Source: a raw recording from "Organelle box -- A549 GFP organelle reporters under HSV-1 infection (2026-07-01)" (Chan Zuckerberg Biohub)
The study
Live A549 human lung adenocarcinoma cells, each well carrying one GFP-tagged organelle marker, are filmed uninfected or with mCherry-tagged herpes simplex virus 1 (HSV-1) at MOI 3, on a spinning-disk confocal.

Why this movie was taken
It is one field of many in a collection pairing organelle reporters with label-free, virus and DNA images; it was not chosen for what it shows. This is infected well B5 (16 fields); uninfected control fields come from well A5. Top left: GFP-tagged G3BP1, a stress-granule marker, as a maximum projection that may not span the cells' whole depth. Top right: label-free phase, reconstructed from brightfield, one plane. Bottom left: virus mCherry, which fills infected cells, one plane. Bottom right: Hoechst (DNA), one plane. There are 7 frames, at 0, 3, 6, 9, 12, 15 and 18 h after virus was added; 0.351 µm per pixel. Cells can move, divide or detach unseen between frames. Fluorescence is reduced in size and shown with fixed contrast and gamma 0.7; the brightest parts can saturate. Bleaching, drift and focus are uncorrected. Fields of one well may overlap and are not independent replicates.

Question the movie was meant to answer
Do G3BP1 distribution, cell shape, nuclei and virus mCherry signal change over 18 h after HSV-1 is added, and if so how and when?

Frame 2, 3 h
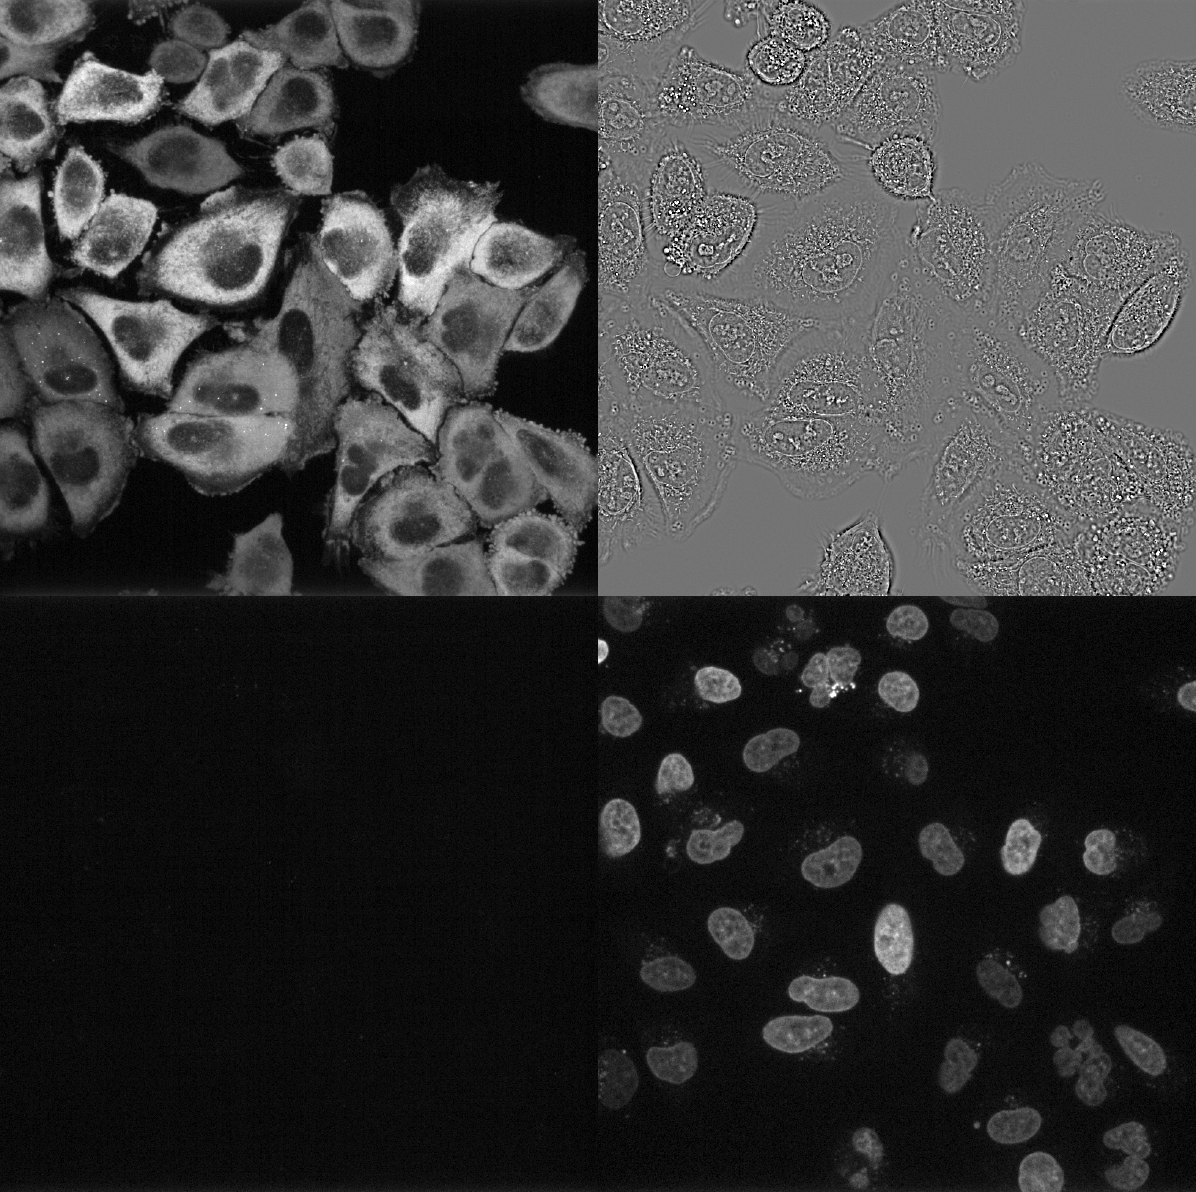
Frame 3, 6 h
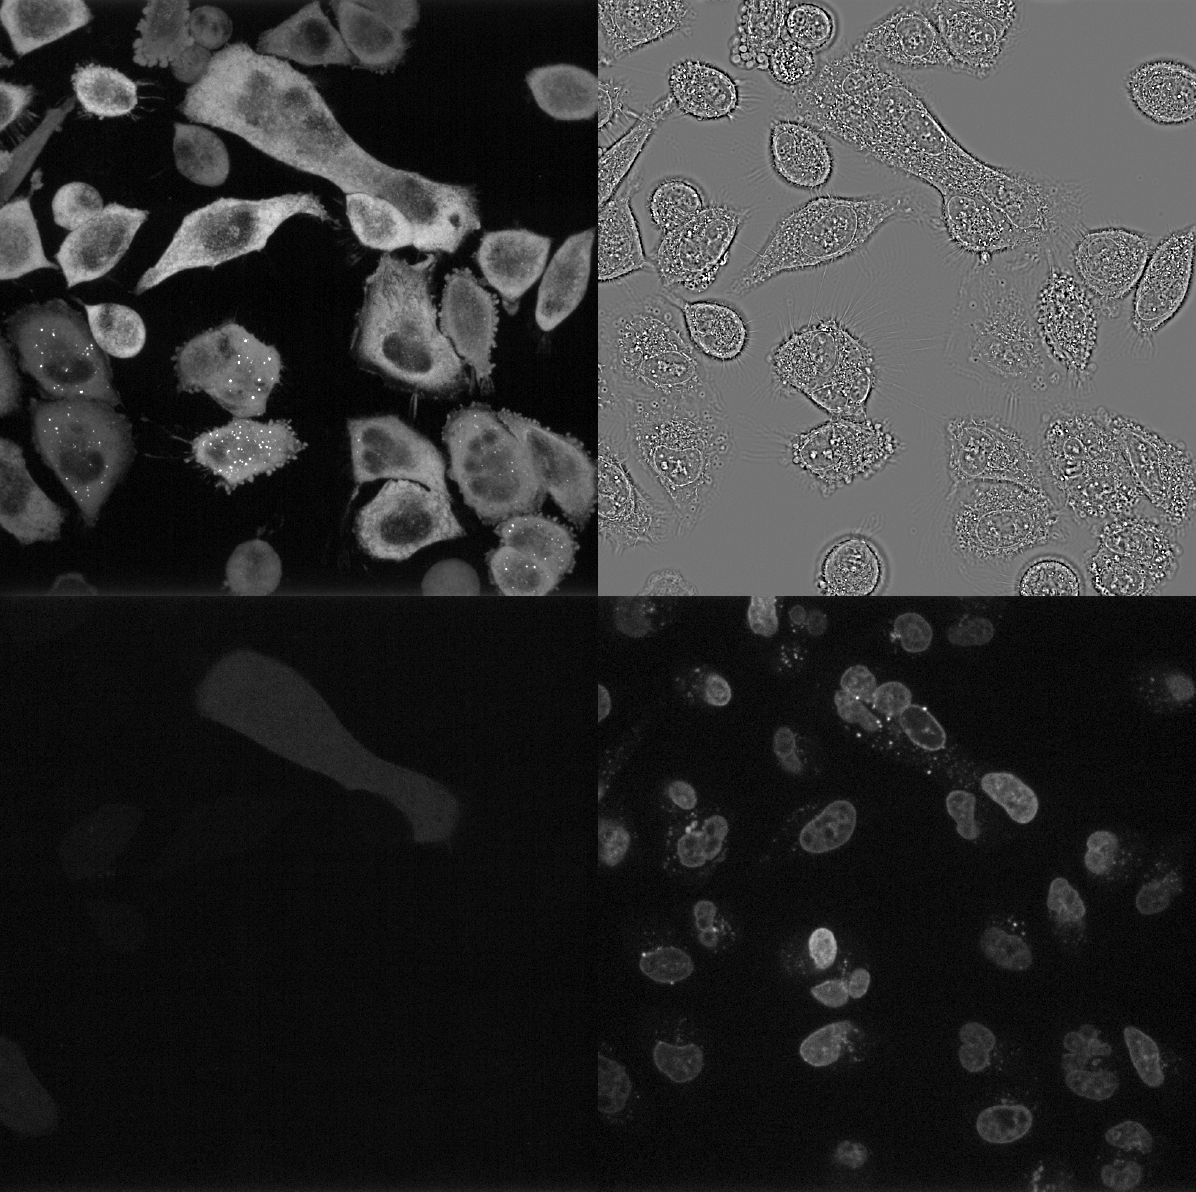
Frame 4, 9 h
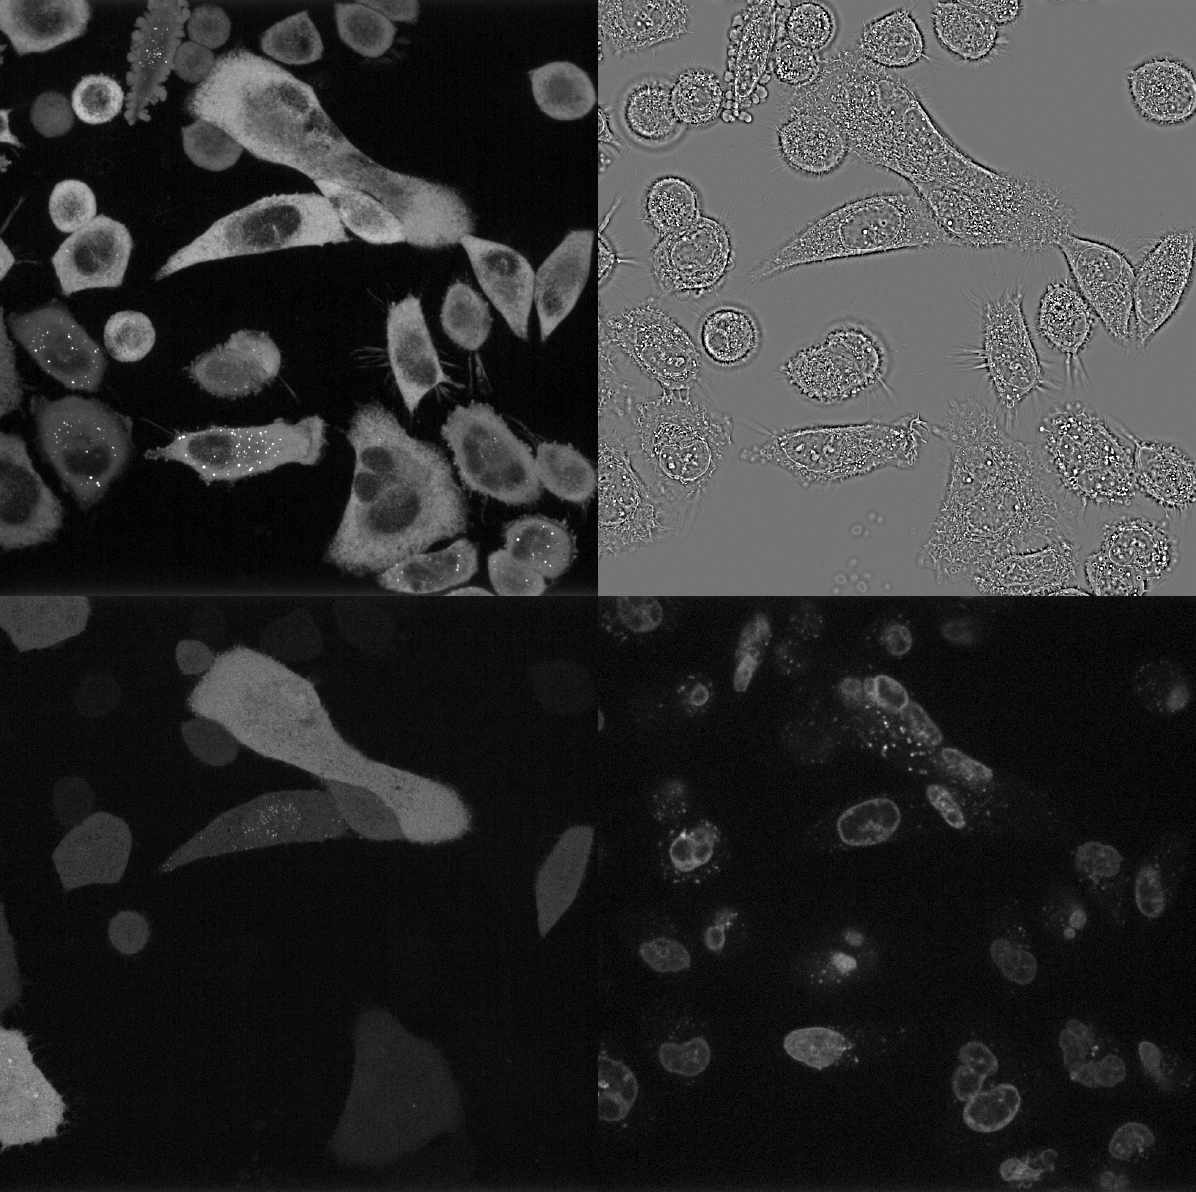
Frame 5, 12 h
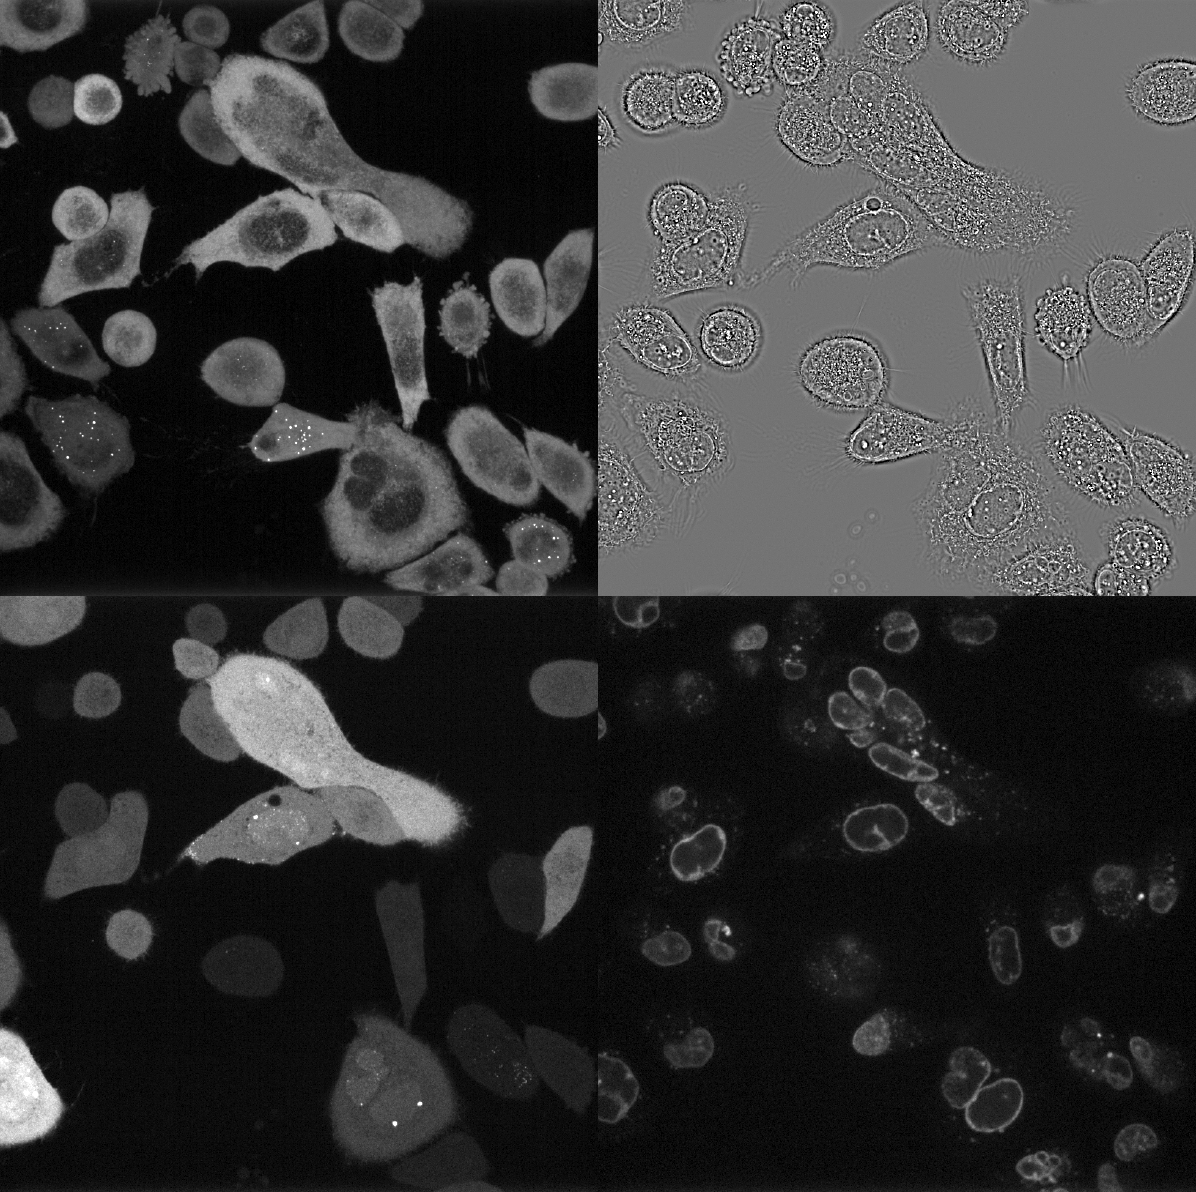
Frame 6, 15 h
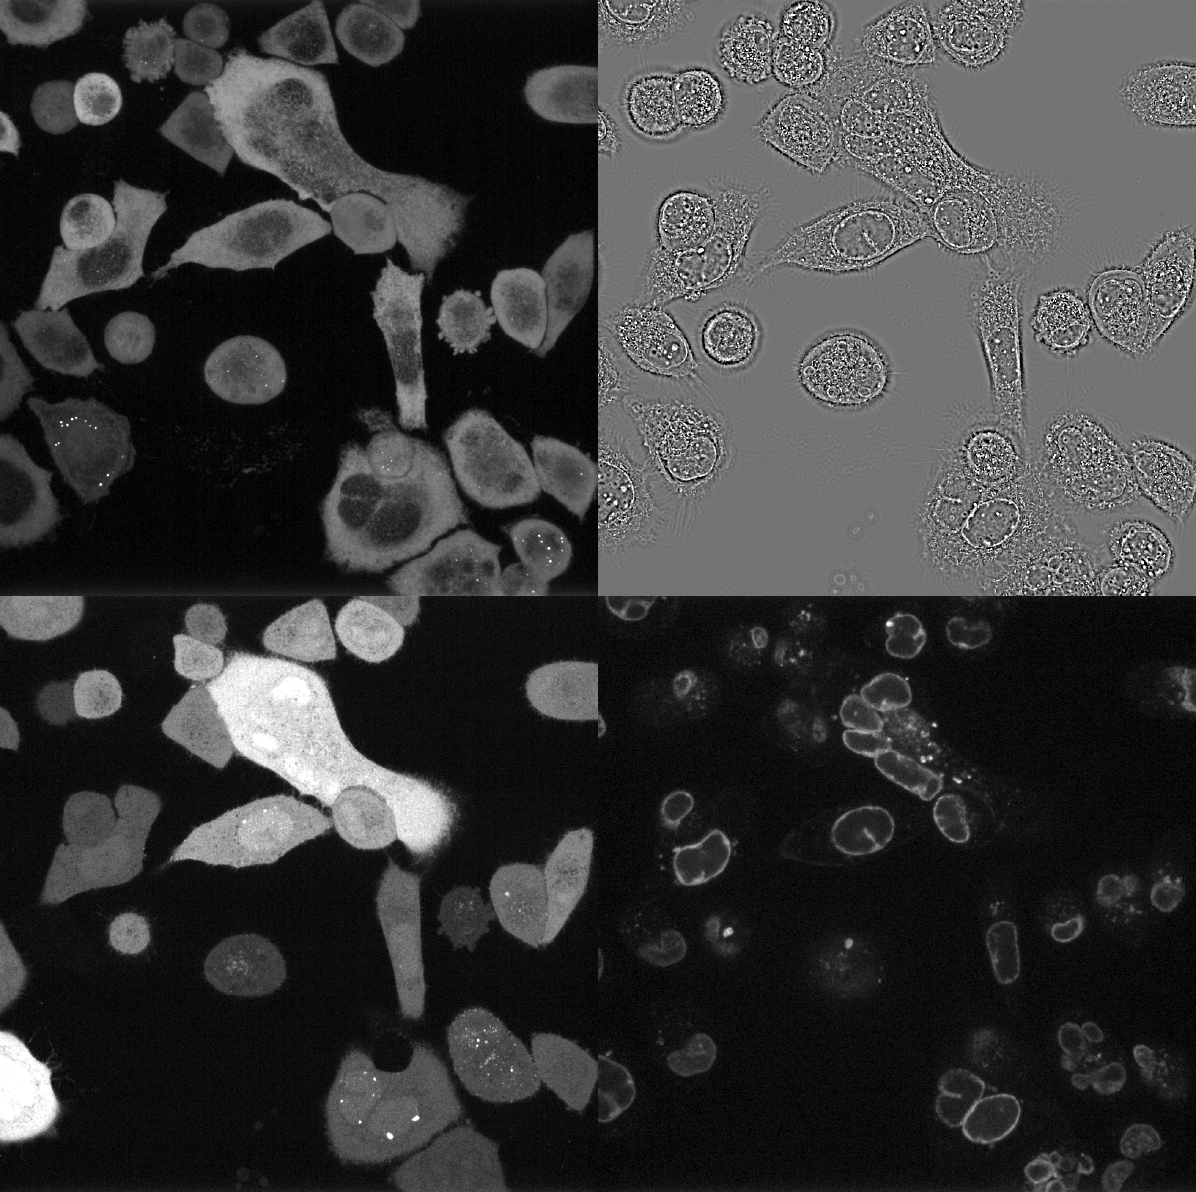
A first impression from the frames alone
Neighbouring granule-bearing cells diverge: one loses foci as virus mCherry appears, the other keeps foci and stays dark. Seen: both cells are flat with G3BP1 foci by 6 h. The upper one loses most foci by 15 h, when mCherry first becomes barely detectable, and is clearly positive at 18 h. The lower one still has bright foci and no visible mCherry. The pair share a local setting and similar G3BP1 brightness, which makes a simple well-wide or recovery explanation less attractive. Known: HSV-1 can activate PKR, and viral proteins counter PKR signalling and granule assembly. Inference: the foci may mark a cell holding infection in a translationally stalled state, with granule loss marking escape. The reverse order, stress relief first and viral expression after, fits equally well at 3 h sampling. One central cell and one dark dotted cell depart from the rule.

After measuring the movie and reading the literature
Stress dots mark cells where virus glows late
In one herpesvirus-treated well, cells with bright dots of the stress-granule protein G3BP1 mostly had no visible virus signal, and in 10 of 15 tracked dotted cells the signal appeared in the 3-hour frame when the dots faded or the next one.

What cannot be tested here comes first: nothing measures translation, eIF2alpha phosphorylation, other granule proteins or viral genomes, sampling is 3 h, and all infected fields are one well. Cause and mechanism are therefore inference.

Two neighbouring A549 cells at the left edge diverge after the same inoculum. Both gain bright G3BP1 foci, as stress granules would appear. In the upper cell foci peak at 23 at 9 h, then fall to 7 and 1; viral mCherry is at background until 12 h, barely seen at 15 h (+1.15) and clear at 18 h (+15). The lower cell peaks at the same 23, has 14 at 15 h and 5 at 18 h, and never rises above background. The description holds, but the dark cell is losing foci too, so foci loss need not bring mCherry by 18 h.

In four infected fields foci are denser in mCherry-dark than bright-red cell area (12 h: 2.50 against 0.13 per 1000 px) and rare in two uninfected fields (0.10-0.18). Late frames blur this: at 18 h red cells in one field carry more foci than dark ones. Of 15 hand-tracked dotted cells in two fields, 10 turn red in the frame their foci go or the next, 3 contradict the order and 2 never turn red. My permutation p of 0.003 counted those two as matches and should not be relied on; average lag was not significant (p=0.18). Among mCherry-dark cells, dotted ones turned red in 7 of 28 three-hour intervals and undotted ones in 53 of 71. The direction is the same in all four fields but clear in two.

The leading reading, at about 45%, is that foci mark translation arrest in virus-exposed cells and the reporter appears as the arrest lifts. Nearly as likely, foci mark cells with little or late virus, which would turn red late anyway. Projection could hide foci when cells round, and a single mCherry plane clipped near black could hide weak signal; for the flat upper cell, with steady G3BP1 level, this is unlikely.

No paper accompanies the data. Both fates are in print for Sendai virus in A549 G3BP1-GFP cells: reporter rises after granules disassemble in some cells and stays low in others (PMC10695362). HSV-1-induced G3BP1 granules with reduced translation are also published (PMC13431489), while a review says HSV-1 F and KOS do not accumulate granules (PMC4810271). Left as new is single-cell timing against an HSV-1 reporter, which I did not find. Faster filming, immediate-early staining and PKR or PERK inhibition would decide.

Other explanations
1) Foci mark cells with little, late or no infection that respond to inoculum or secreted stress; onset is late for that reason and fading is separate (about 35%). For: dotted cells were picked while dark; some stay dark to 18 h; lower cell fades anyway. Against: the 10/12 alignment exceeds the 56% expected, but this is weak and its p was not computed.
2) General timing: foci fade and reporter rises over the same hours in all cells (about 12%). For: mean lag not better than shuffled (p=0.18), lower cell. Against: fate difference is in the same direction in all four intervals.
3) Culture, GFP-overexpression or imaging stress rather than virus (<4%): uninfected fields stay at 0.10-0.18, but they are a different well.
4) Optical or processing artefact (about 4%). GFP is a maximum projection that may not span the cell, so foci could leave the range as cells round; mCherry is one plane and display-clipped near black, so weak signal could be missed; overlapping cells are projected together (cell C lies on another). Against for the pair: the upper cell stays flat with steady G3BP1 level as foci vanish, no saturation, and foci do not coincide with red specks. Not testable for every cell without the raw stacks.
5) Foci may be RNase L-dependent bodies or other G3BP1 assemblies; one marker cannot tell. Ordering would hold, mechanism would change.

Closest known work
PMC10695362 (opened): nearest. A549 G3BP1-GFP with reporter Sendai virus at MOI 3 plus copy-back genomes; SG-positive cells look nearly uninfected by reporter; Fig 7A series 1 is described as reporter rising once SGs disassemble, series 3 as losing SGs and staying low. Low puromycin in SG-positive cells; G3BP1/2 knockout does not restore translation. Same: cell line, marker, both fates of our pair. Different: RNA virus, copy-back trigger, and in finer tracking the reporter came first and then fell. Left as new: the same pattern with reporter HSV-1.
PMC4810271 (review, opened): HSV-1 F and KOS reported not to accumulate SGs; vhs-defective HSV-1 does late. Per-cell timing not described in the passages read.
PMC13431489 (opened): HSV-1 MOI 1 in HT1080 GFP-G3BP1; SG-positive cells increase at 24-36 h with reduced OPP; needs viral replication, STING and PERK. No timing against a viral reporter in the passages read.
PMC9327678 (opened): vhs-GFP HSV-1 raises p-PKR without PABPC1 foci.
PMC9925369 (opened): A3B, PKR and SGs limit viral protein.
PMC12011305 (abstract only): HSV-1 hyperactivates PKR without ADAR1.
PMC5671993 (abstract only): HSV-1 onset varies by more than 3 h between cells; supports rival 1.

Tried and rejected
A plain Laplacian spot count was dominated by cytoplasmic texture and gave as many or more spots in controls. Local-contrast detection first picked up spiky edges, then excluded. One script returned nothing and was rerun. Strict linking gave 45 cell-intervals and was loosened to 126. The permutation p=0.003 is withdrawn as evidence because it scored two never-red cells as matches; a corrected test could not be run for lack of calls. Mean absolute lag p=0.18. Red specks tested as crosstalk: 1 of 17 coincides. Identity of cell C between 12 and 15 h and 4a between 9 and 12 h is probable only. Dotted cells were hand-picked. Whole-field foci counts fluctuate and were not used. Not run for lack of calls or data: per-cell tracking in B_5_4 and B_5_15, and any test of translation, viral genomes or raw depth.

